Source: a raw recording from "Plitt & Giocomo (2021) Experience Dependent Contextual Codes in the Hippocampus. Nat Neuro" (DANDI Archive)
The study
Head-fixed mice run virtual linear tracks whose appearance is blended between two extremes (morph 0 and 1) while hippocampal CA1 is imaged through an implanted cannula. Groups differ in which morphs they saw in training; the study asks how prior experience shapes the coding of position and context.

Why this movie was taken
It is one of many sessions, an excerpt not chosen for its content. Awake male mouse R1 (CaMKII-cre), rare morph group, trained largely on the extremes. Two-photon imaging of the pyramidal layer; GCaMP6f in excitatory neurons brightens as calcium rises with firing. Left: fluorescence. Right: same field, rise above each pixel's clip median divided by local noise; bright spots are active cells, fine speckle is noise. 140 frames, 0-44.95 s, about 0.32 s apart (5 raw frames averaged), binned, rigidly aligned, smoothed over neighbouring frames; brief events are blurred. No scale. Lap 34 (morph 0.25) ends at 1.0 s; lap 35 (0.25) 2.8-15.3 s; lap 36 (1) 26.1-38.9 s; lap 37 (0.5) from 41.0 s. Reward 33.6 s (320 cm). Licking 7.8-10.9, 28.5-31.4, 33.2-37.6 s. Running is slowest around 10-12 s and 32-36 s, and continues between laps.

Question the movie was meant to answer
Which cells in the field become active, when, and how does this relate to laps, track position, running and reward?

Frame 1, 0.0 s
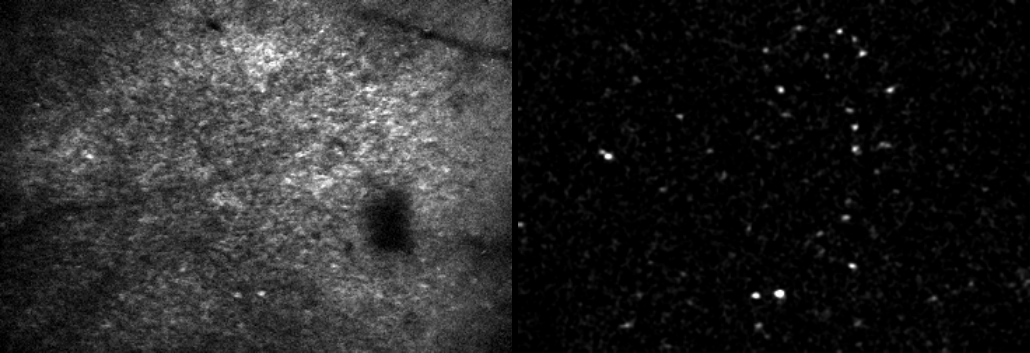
This is the pyramidal layer of hippocampal CA1, a densely packed sheet of excitatory neurons whose GCaMP6f brightens as spiking lets calcium in. The dark line and the dark patch are probably blood vessels, or their shadows, where few labelled cells can be seen. In CA1 generally, each pyramidal cell combines input from CA3 and entorhinal cortex while local interneurons hold most cells quiet. Many fire only within a stretch of track, their place field, and can change rate or location when the context changes (remapping). This mouse trained largely on the two extreme morphs, so the experiment asks whether its cells treat blended tracks as one familiar context or the other, or as something graded.

At this moment the mouse is finishing lap 34, at morph 0.25, and the population is sparsely active: a neighbouring pair of cells stands out most strongly, with another bright spot far across the sheet and a looser scatter of weaker ones near the dark patch and beyond it. The active cells lie among many silent ones, as expected because CA1 place fields are not laid out as a map of the track. They could be end-of-track place cells, but GCaMP6f decays over hundreds of milliseconds, so some may have fired slightly earlier. A single frame cannot separate position from running or chance firing.

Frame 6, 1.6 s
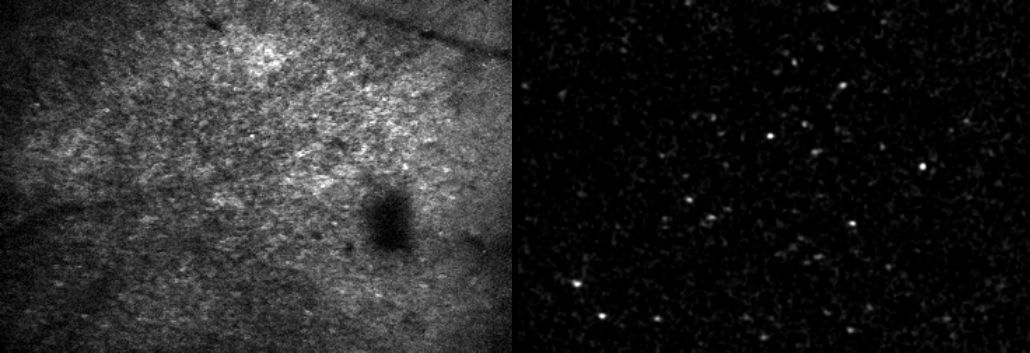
The active set turns over almost completely as lap 34 ends: one small group falls silent while another, scattered elsewhere in the sheet, starts firing. The neighbouring pair does not switch off as a unit. One cell dims by 0.6 s, its partner stays bright a little longer, and both are nearly dark at 1.0 s; the bright cell far across the sheet follows by 1.3 s. Because GCaMP6f decays slowly, their spiking probably stopped earlier, while the mouse was still on the track. A new cell peaks at 1.0-1.3 s and is already fading, and others, including two near the sheet's edge, are bright at 1.6 s, between laps.

A thin, curved process also lights from about 0.6 s, peaks near 1.0 s and is gone by 1.6 s. It is probably a dendrite filled with calcium by back-propagating or local spikes, though an axon is possible.

This handover fits place cells passing activity along during continued running, but only recurrence at later lap ends could tie these cells to position.

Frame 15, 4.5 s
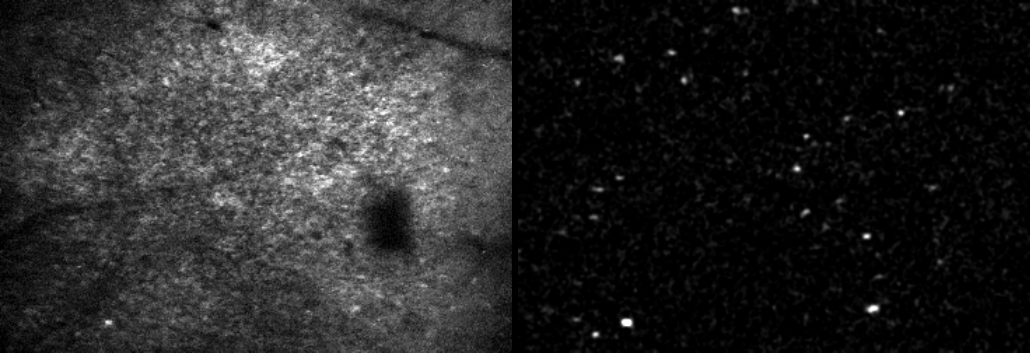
The population passes activity from one sparse set of cells to the next as the mouse crosses from the gap between laps into lap 35 (morph 0.25, from 2.8 s). The cells bright at 1.6 s are mostly dark by 2.6 s. One cell beside the vessel then dominates: it appears at 1.9 s, is strongest around 2.6 s, when even its raw fluorescence stands out, and fades to a trace by 3.9 s. It began before the lap, so the track's opening cues alone did not trigger it. Its slow fade probably reflects calcium clearance and indicator decay after a burst ending near lap start.

On the track, different cells follow: one is bright at 3.2-3.6 s, another peaks at 3.9 s, and two far apart near the sheet's lower edge are strong by 4.5 s. These relays resemble place cells tiling the early track, though elapsed time or running could also order them. The starts of laps 36 and 37 offer a test, with remapping a possible confound because their morphs differ.

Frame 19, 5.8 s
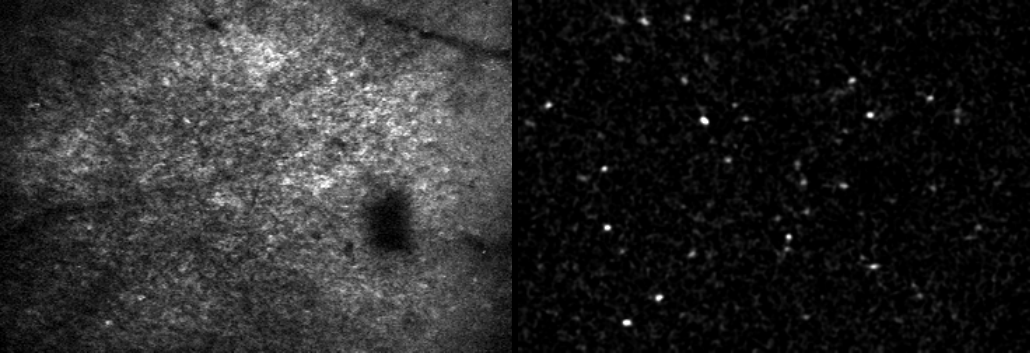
The running mouse's CA1 keeps passing activity through small, scattered sets of cells, about 1.7-3 s into lap 35. Of the two cells strong near the lower edge at 4.5 s, one fades by 5.2 s, while the other stays bright throughout, though its raw fluorescence dims. The persistent cell may have fired longer, as in a wider place field, or had a larger burst that is still decaying.

Meanwhile two cells in the upper sheet peak at 4.9-5.2 s, two others are strongest around 5.2-5.5 s, and a further cell emerges at 5.5 s and is bright by 5.8 s, visible in raw fluorescence too. The overlapping rises and decays fit neighbouring place fields being crossed in turn, with cells close in time often far apart in tissue. Licking has not begun, so licking itself is not driving this handover, but a single pass cannot separate position from elapsed time or running.

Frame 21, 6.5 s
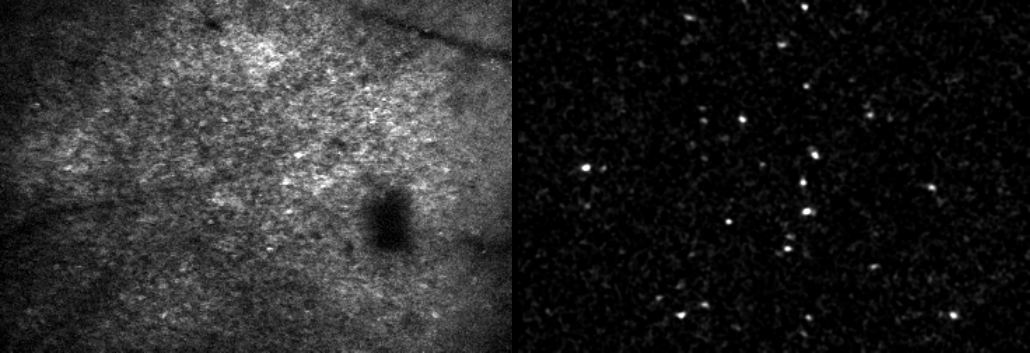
CA1 hands activity to a largely new group of cells about 3-3.7 s into lap 35, still before licking starts. A bright cell near the lower edge drops to a trace by 6.1 s, and the strong upper-sheet cell holds through 6.1 s before fading by 6.5 s. Meanwhile, several cells in a loose row beside the dark patch rise from faint or silent at 5.8 s to strong by 6.5 s, some clearly in raw fluorescence too. A cell at the far side goes from barely visible to very bright between 6.1 and 6.5 s, suggesting a sudden burst.

Two adjacent cells peak in turn: one is bright first, both are lit at 6.1 s, then only the second stays strong. Neighbours can therefore have overlapping but offset activity, as if their place fields were staggered. The row's staggered, soma-sized signals point to separate cells rather than one dendrite. Their closeness may be chance, since others light up far away at the same time.

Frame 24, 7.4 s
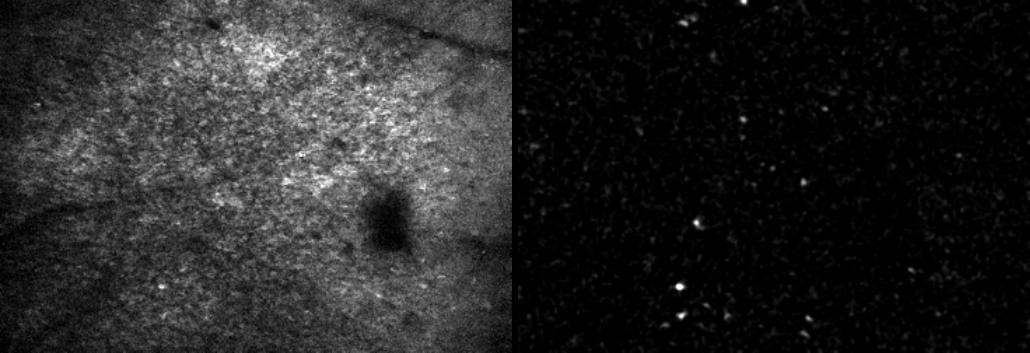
CA1 thins out to a few active cells about 4-4.6 s into lap 35, because far more cells fall silent than start firing. The row beside the dark patch dims together by 6.8 s and is nearly gone at 7.1 s, apart from one weak, fluctuating cell. A loss this fast fits short bursts that ended near 6.5 s, with calcium then cleared and the indicator decaying. Other cells decay later: one far from the patch stays bright through 7.1 s and is dark by 7.4 s.

The new recruits are few. One cell in the lower sheet rises from 6.8 s and is strong by 7.1-7.4 s, in raw fluorescence too, beside a neighbour that was already active and persists. Another emerges at 7.4 s.

The lull precedes the first licks (7.8 s), so licking did not cause it. Perhaps few recorded place fields cover this stretch, or running or network state changed; another morph 0.25 lap would help decide.

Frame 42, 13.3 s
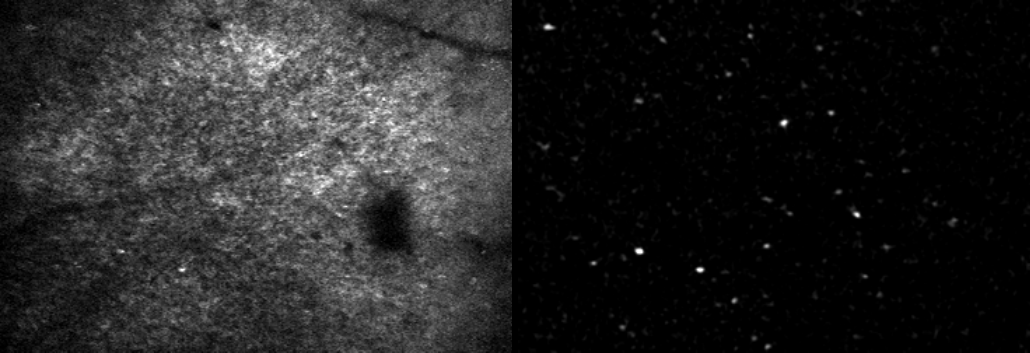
CA1 falls almost silent as the mouse starts licking, then recruits cells again late in lap 35. The lower-sheet cells strong at 7.4 s are dark by 8.4 s, when only one weak cell stands out, and at 9.4 s a single lower-sheet cell is the most obvious. A few scattered cells are active by 10.3 s, and by 11.3 s, just after licking ends, several are strong, including two close together beside the dark patch. Largely different sets follow at 12.3 s, led by a very bright upper-sheet cell clear in raw fluorescence, and at 13.3 s.

The recovery begins while running is slowest, so speed alone does not set how many cells fire. No reward is listed for this lap, so reward delivery probably did not trigger it. Place fields late on the track could explain the handover, while the lull may reflect few recorded fields there or a change of network state during anticipatory licking. Lap 36's licking offers a comparison, though at morph 1.

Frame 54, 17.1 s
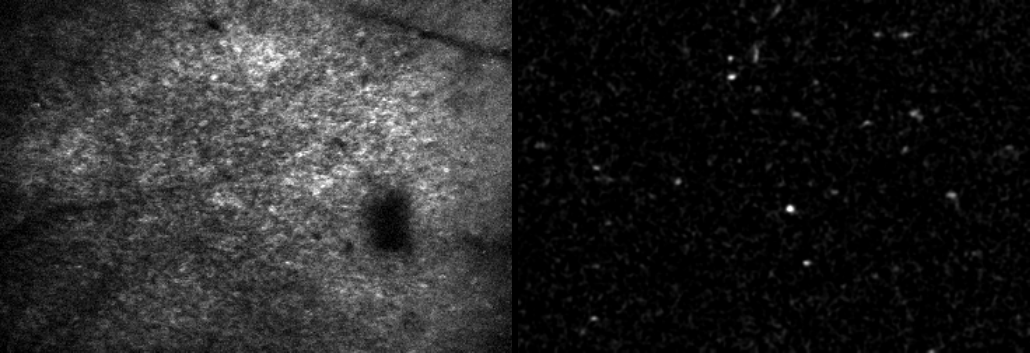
CA1 replays its earlier end-of-lap order as the mouse finishes lap 35 and runs on into the gap. Many sites active around the end of lap 34, about twenty against two expected by chance, become active again in a broadly similar order. The neighbouring pair bright at 0.0-0.3 s, near 400 cm, returns at 14.6 s at about the same position; cells from 1.3-1.6 s return by 15.2-15.5 s; and the vessel-side cell that dominated at 2.6 s fires again at 16.2-16.8 s, with another cell below the vessel that had accompanied it. Both laps are morph 0.25, so the on-track part is what place cells should do, although it is only two passes.

Other cells are new: a lower-sheet cell is joined by a neighbour at 13.9 s, and one near the dark patch rises to very bright by 15.8 s, its peak shifting slightly by 17.1 s as a close neighbour probably takes over.

Firing in the gap is therefore repeatable, not random. The vessel-side cell peaks about 1.2 s after lap 35 but 1.6 s after lap 34; running was faster this time, so distance run fits a little better than elapsed time, though gap cues remain possible.

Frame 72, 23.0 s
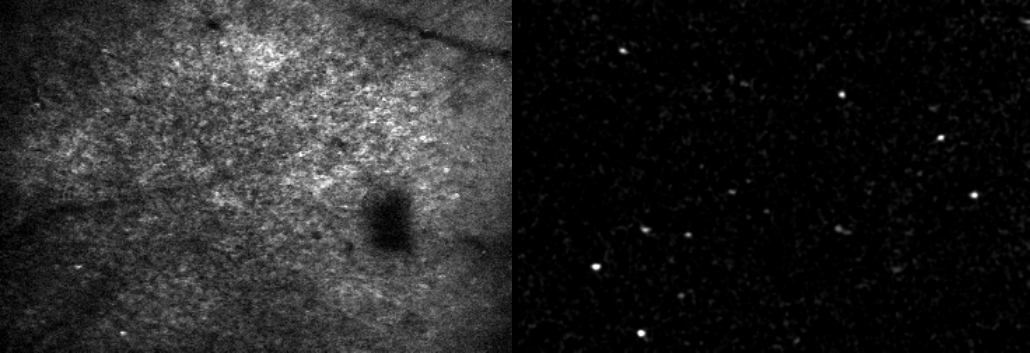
CA1 keeps activity moving through scattered cells deep into the gap, about 2-8 s after lap 35, with no track or licking to pace it. The cells strong at 17.1 s are mostly dark by 18.1 s, when an edge cell and a few others stand out. Later samples show largely new sets.

The turnover is not strictly one-way. A cell above the dark patch is moderately bright at 18.1 s, faint at 19.1 s and much brighter at 20.0 s, so it probably fired again. A lower-sheet cell climbs from weak at 22.0 s to strong at 23.0 s, in raw fluorescence too, joining several cells across the sheet that were dark a second earlier.

Such firing may reflect elapsed time or running distance: in other work CA1 forms sequences during running delays. Repeated bursts also fit less ordered, internally driven firing. The gaps beside laps 34 and 36 last only about 2 s, so this movie offers no second long gap to test whether the order recurs.

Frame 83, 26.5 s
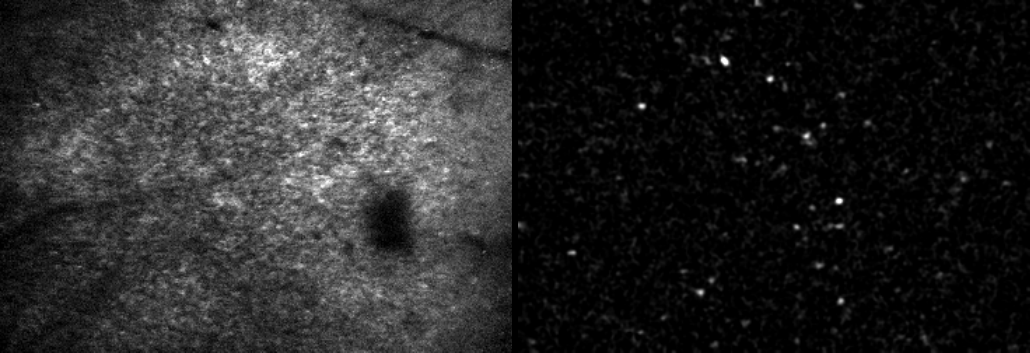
CA1 falls to one or two strongly active cells late in the gap, then recruits a scattered group as lap 36 (morph 1) begins at 26.1 s. Most cells strong at 23.0 s are faint or dark by 23.6 s. Three cells far apart then peak in turn: an upper-sheet cell at 24.3 s, a second across the sheet at 25.2 s, and a third near the dark patch by 25.5-25.9 s. The last two are clear in raw fluorescence. The overlapping rises and decays fit separate bursts. This is one of the quietest stretches so far, yet the mouse runs at about 55-65 cm/s without licking, so fast running by itself does not keep many cells active.

By 26.5 s that third cell is faint and several others are bright, mostly in the upper sheet. The track's appearance could have triggered them, but one beside the dark patch was already faintly active at 25.9 s, so elapsed time or running may contribute. Speckle is also stronger now, so the weakest spots may not be firing cells. With a different morph, any mismatch with lap 35's start could reflect remapping or simple variability.

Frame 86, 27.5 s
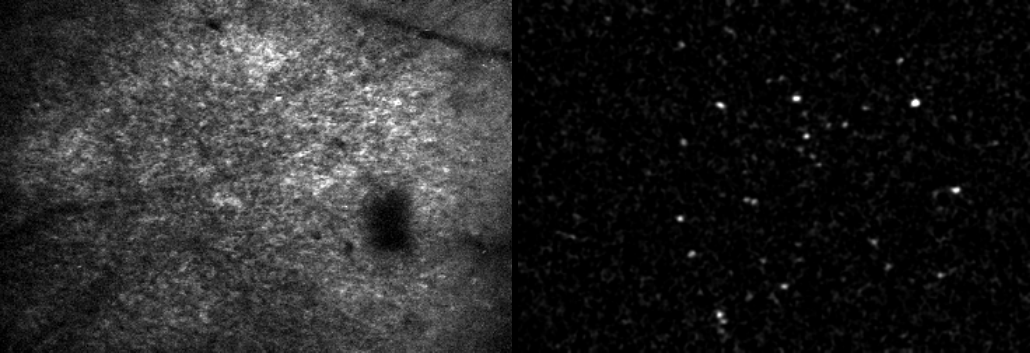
CA1 passes activity to a largely new set of cells about 0.4-1.4 s into lap 36 (morph 1), before licking starts. The cell beside the dark patch dims by 26.8 s, and the strongest upper-sheet cell holds until then before fading at 27.2 s. A cell beyond the patch goes from near background at 26.5 s to bright at 26.8 s, peaks around 27.2 s and then declines; a faint curved extension beside it may be a dendrite. Two upper-sheet cells take over by 27.5 s, both visible in raw fluorescence: one builds over two samples, the other jumps from faint to very bright in about 0.3 s, probably a sudden burst.

One cell near the middle of the upper sheet stays active throughout, as if its field were wider or it fired repeatedly. Two spots that were weak at 26.5 s strengthened at 26.8 s, so at least some were firing cells rather than speckle. The relay fits early-track place fields, though its order could also follow time or running.

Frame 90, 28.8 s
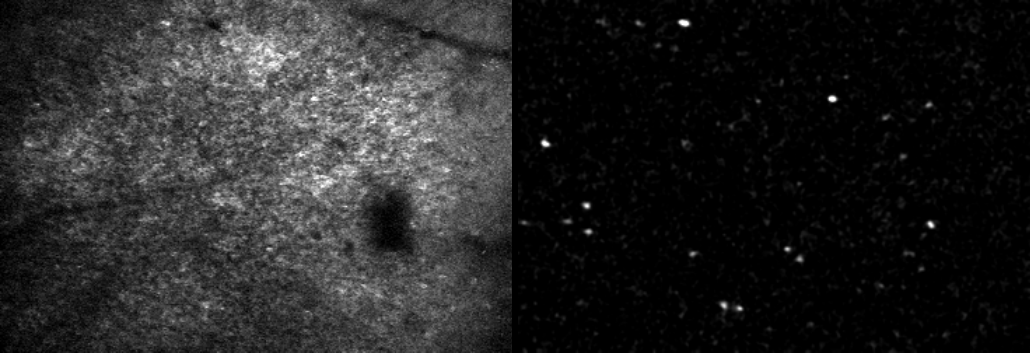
CA1 hands activity to a largely new set of cells about 1.4-2.7 s into lap 36, and the population does not fall quiet as licking begins at 28.5 s. The bright upper-sheet cell holds through 28.1 s and is dark by 28.5 s, while another nearby goes from faint to very bright over the same step. A cell near the top edge follows, and by 28.8 s a cell at the far edge and one beside the dark patch have also become strong; the top-edge cell is clear in raw fluorescence.

Two neighbours below the patch are again staggered: one is strong at 28.1-28.5 s and dims as the other strengthens, suggesting offset fields.

Lick onset alone therefore probably does not silence CA1, which weakens that reading of lap 35's lull. Licking starts earlier on this lap, and the morph differs. The new cells could reflect position, lick-related input or elapsed time; smoothing over neighbouring frames blurs whether they fired before the first lick.

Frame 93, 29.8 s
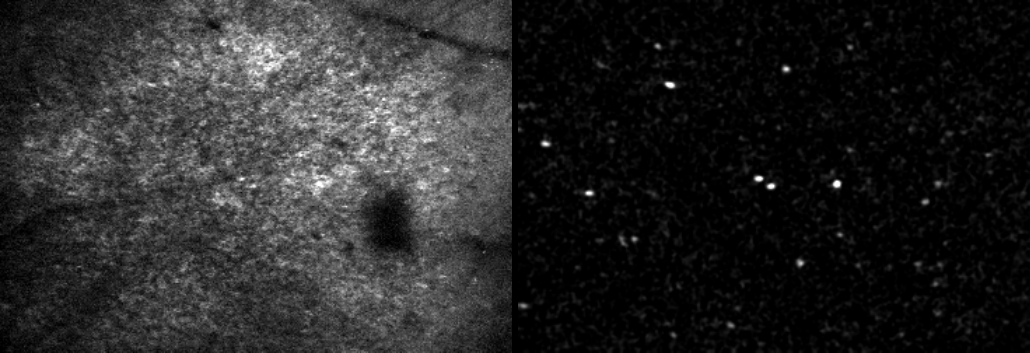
CA1 keeps recruiting new cells about 0.6-1.3 s into licking, so sustained licking, like its onset, does not silence the population on this lap. The top-edge cell and the bright upper-sheet cell both fade through 29.1 s and are nearly dark by 29.4 s. Another upper-sheet cell appears at 29.1 s and peaks around 29.4 s, while a cell near the dark patch rises from a trace to bright. The far-edge cell stays active throughout, as if its field were wider or its burst larger.

Two neighbours between these groups rise together, faint at 29.4 s and strong by 29.8 s, and the brighter is visible in raw fluorescence. Elsewhere, one cell fades as an adjacent one takes over. Neighbours can therefore be synchronous or staggered: the synchronous pair may share input, overlap in their fields by chance, or differ too briefly for this sampling to resolve. The relay still fits place fields, though time and lick-related input remain possible drivers.

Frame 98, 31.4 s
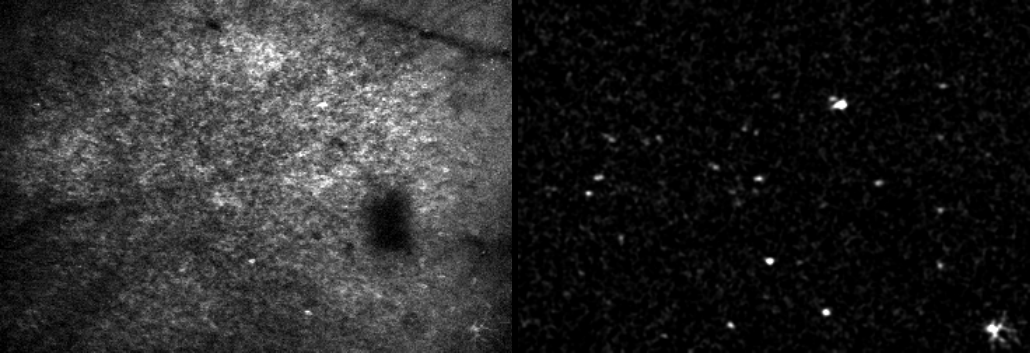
CA1 keeps relaying activity through the rest of the licking bout, and a branched cell now lights up at the sheet's lower corner. The bright upper-sheet cell drops to a trace by 30.1 s. The two neighbours that rose together separate as they fade: one is nearly dark by 30.7 s, while its partner lasts through 31.0 s, so they shared an onset but not a burst duration or size. Below them, one cell peaks near 30.1 s and an adjacent one takes over by 30.7 s, another staggered pair. An upper-sheet cell builds from faint at 30.4 s to very bright by 31.4 s, clear in raw fluorescence.

The corner cell emerges at 30.7 s and brightens through 31.4 s, with processes radiating from its centre. Its outline recalls an astrocyte, but its centre brightens over about a second, as fast as ordinary pyramidal cells in this sheet, and the surrounding tissue stays in focus. A neuron with calcium-filled dendrites lying in the imaging plane is more likely, though one event does not prove the cell type.

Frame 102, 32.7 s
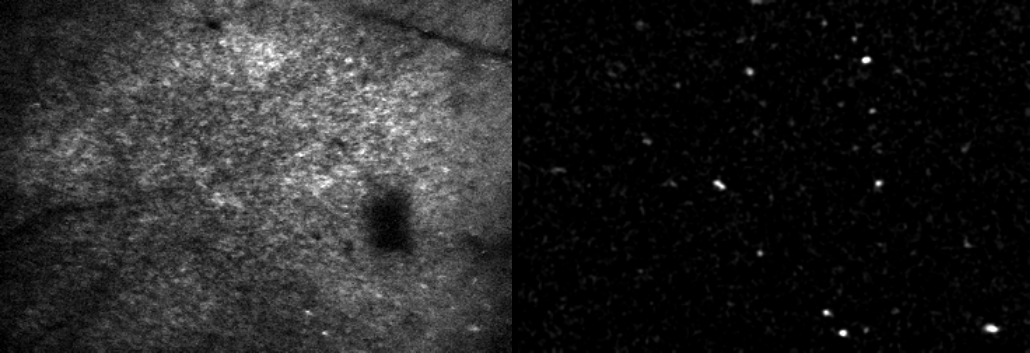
CA1 keeps a sparse relay going in the pause between licking bouts, as the mouse slows toward the reward point. The bright upper-sheet cell holds through 32.0 s and is nearly dark by 32.7 s, while a cell just above the dark patch jumps from faint to very bright by 31.7 s and starts to dim by 32.7 s. New cells then appear, including two upper-sheet cells and an elongated mid-sheet signal, probably two touching cells. Near the lower edge, one cell persists while its neighbour emerges at 32.0 s and overtakes it. Activity before reward (33.6 s) cannot be a response to its delivery; approach to a learned location, slowing or place fields could drive it.

The corner cell's processes peak at 31.7 s, are weak by 32.3 s and gone by 32.7 s, while its centre peaks near 32.0 s and halves in under a second. That fits thin dendrites clearing calcium before the soma of a bursting neuron; whole-cell astrocyte signals typically last several seconds (PMC5524333). The surrounding tissue stays in focus, so a focal shift is an unlikely explanation.

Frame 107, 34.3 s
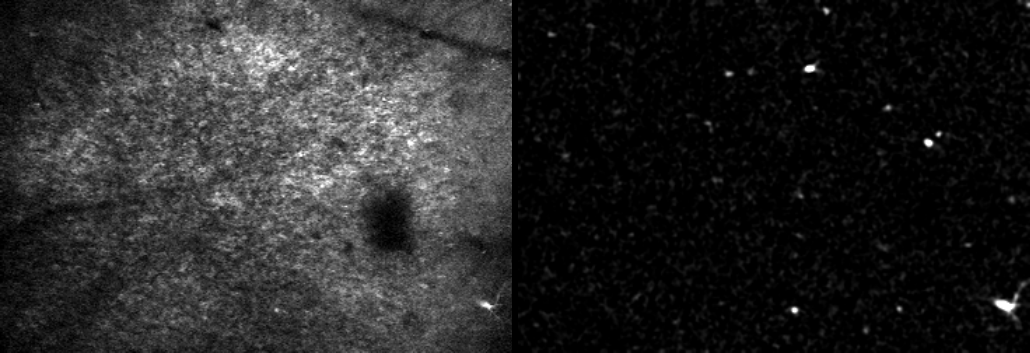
CA1 recruits several cells before reward and others around or after it (33.6 s), so reward delivery cannot explain the whole handover. Two upper-sheet neighbours rise in turn and are both strong by 33.3 s, then fade by 34.3 s. Beyond the dark patch another staggered pair forms: one cell is bright at 33.3 s, its partner appears at 33.6 s and dominates afterwards. An upper-sheet cell, only a faint trace earlier, and a lower-sheet cell strengthen after reward; place, consumption, slowing or reward itself could drive them, and one delivery cannot decide.

A second branched cell lights up beside the first in the corner at 33.0 s, just before reward, and stays bright, clear in raw fluorescence. It is a different cell: the first cell's centre stays at its own place and keeps fading through 33.6 s. The newcomer has one thicker process and finer ones, and brightens within about 0.6 s while the tissue around it stays in focus, so it is probably another neuron whose dendrites fill with calcium. Its longer activity could reflect sustained bursting while the mouse slows almost to a stop.

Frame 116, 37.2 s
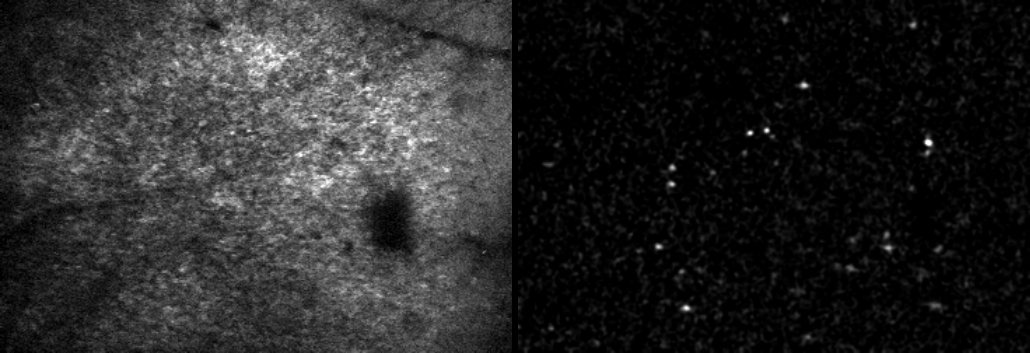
CA1 falls nearly quiet about 2.6 s after reward, while the mouse stands almost still and licks, then recruits a largely new set as it runs off again. Speed averages about 1 cm/s from 34 to 36 s, at about 320 cm, then about 62 cm/s. The upper- and lower-sheet cells strong at 34.3 s fade by 35.6 s; a few others light briefly, including one near the sheet's edge at 34.9 s and one mid-sheet at 35.2-35.6 s, leaving only weak spots at 36.2 s. By 37.2 s several scattered cells are active, still during licking. Standing at one place without running should leave few place cells driven, and resumed movement probably recruits the next ones; the earlier lap 35 lull, when the mouse was still moving, needs another cause.

Beyond the dark patch, the dominant cell of the staggered pair fades before its partner, then the same cell is bright again by 37.2 s, so it fired twice.

The second corner cell loses its processes by 34.9-35.2 s, while its centre dims progressively and is barely visible by 36.2 s. As in its neighbour, dendrites clear before the soma, which favours a neuron.

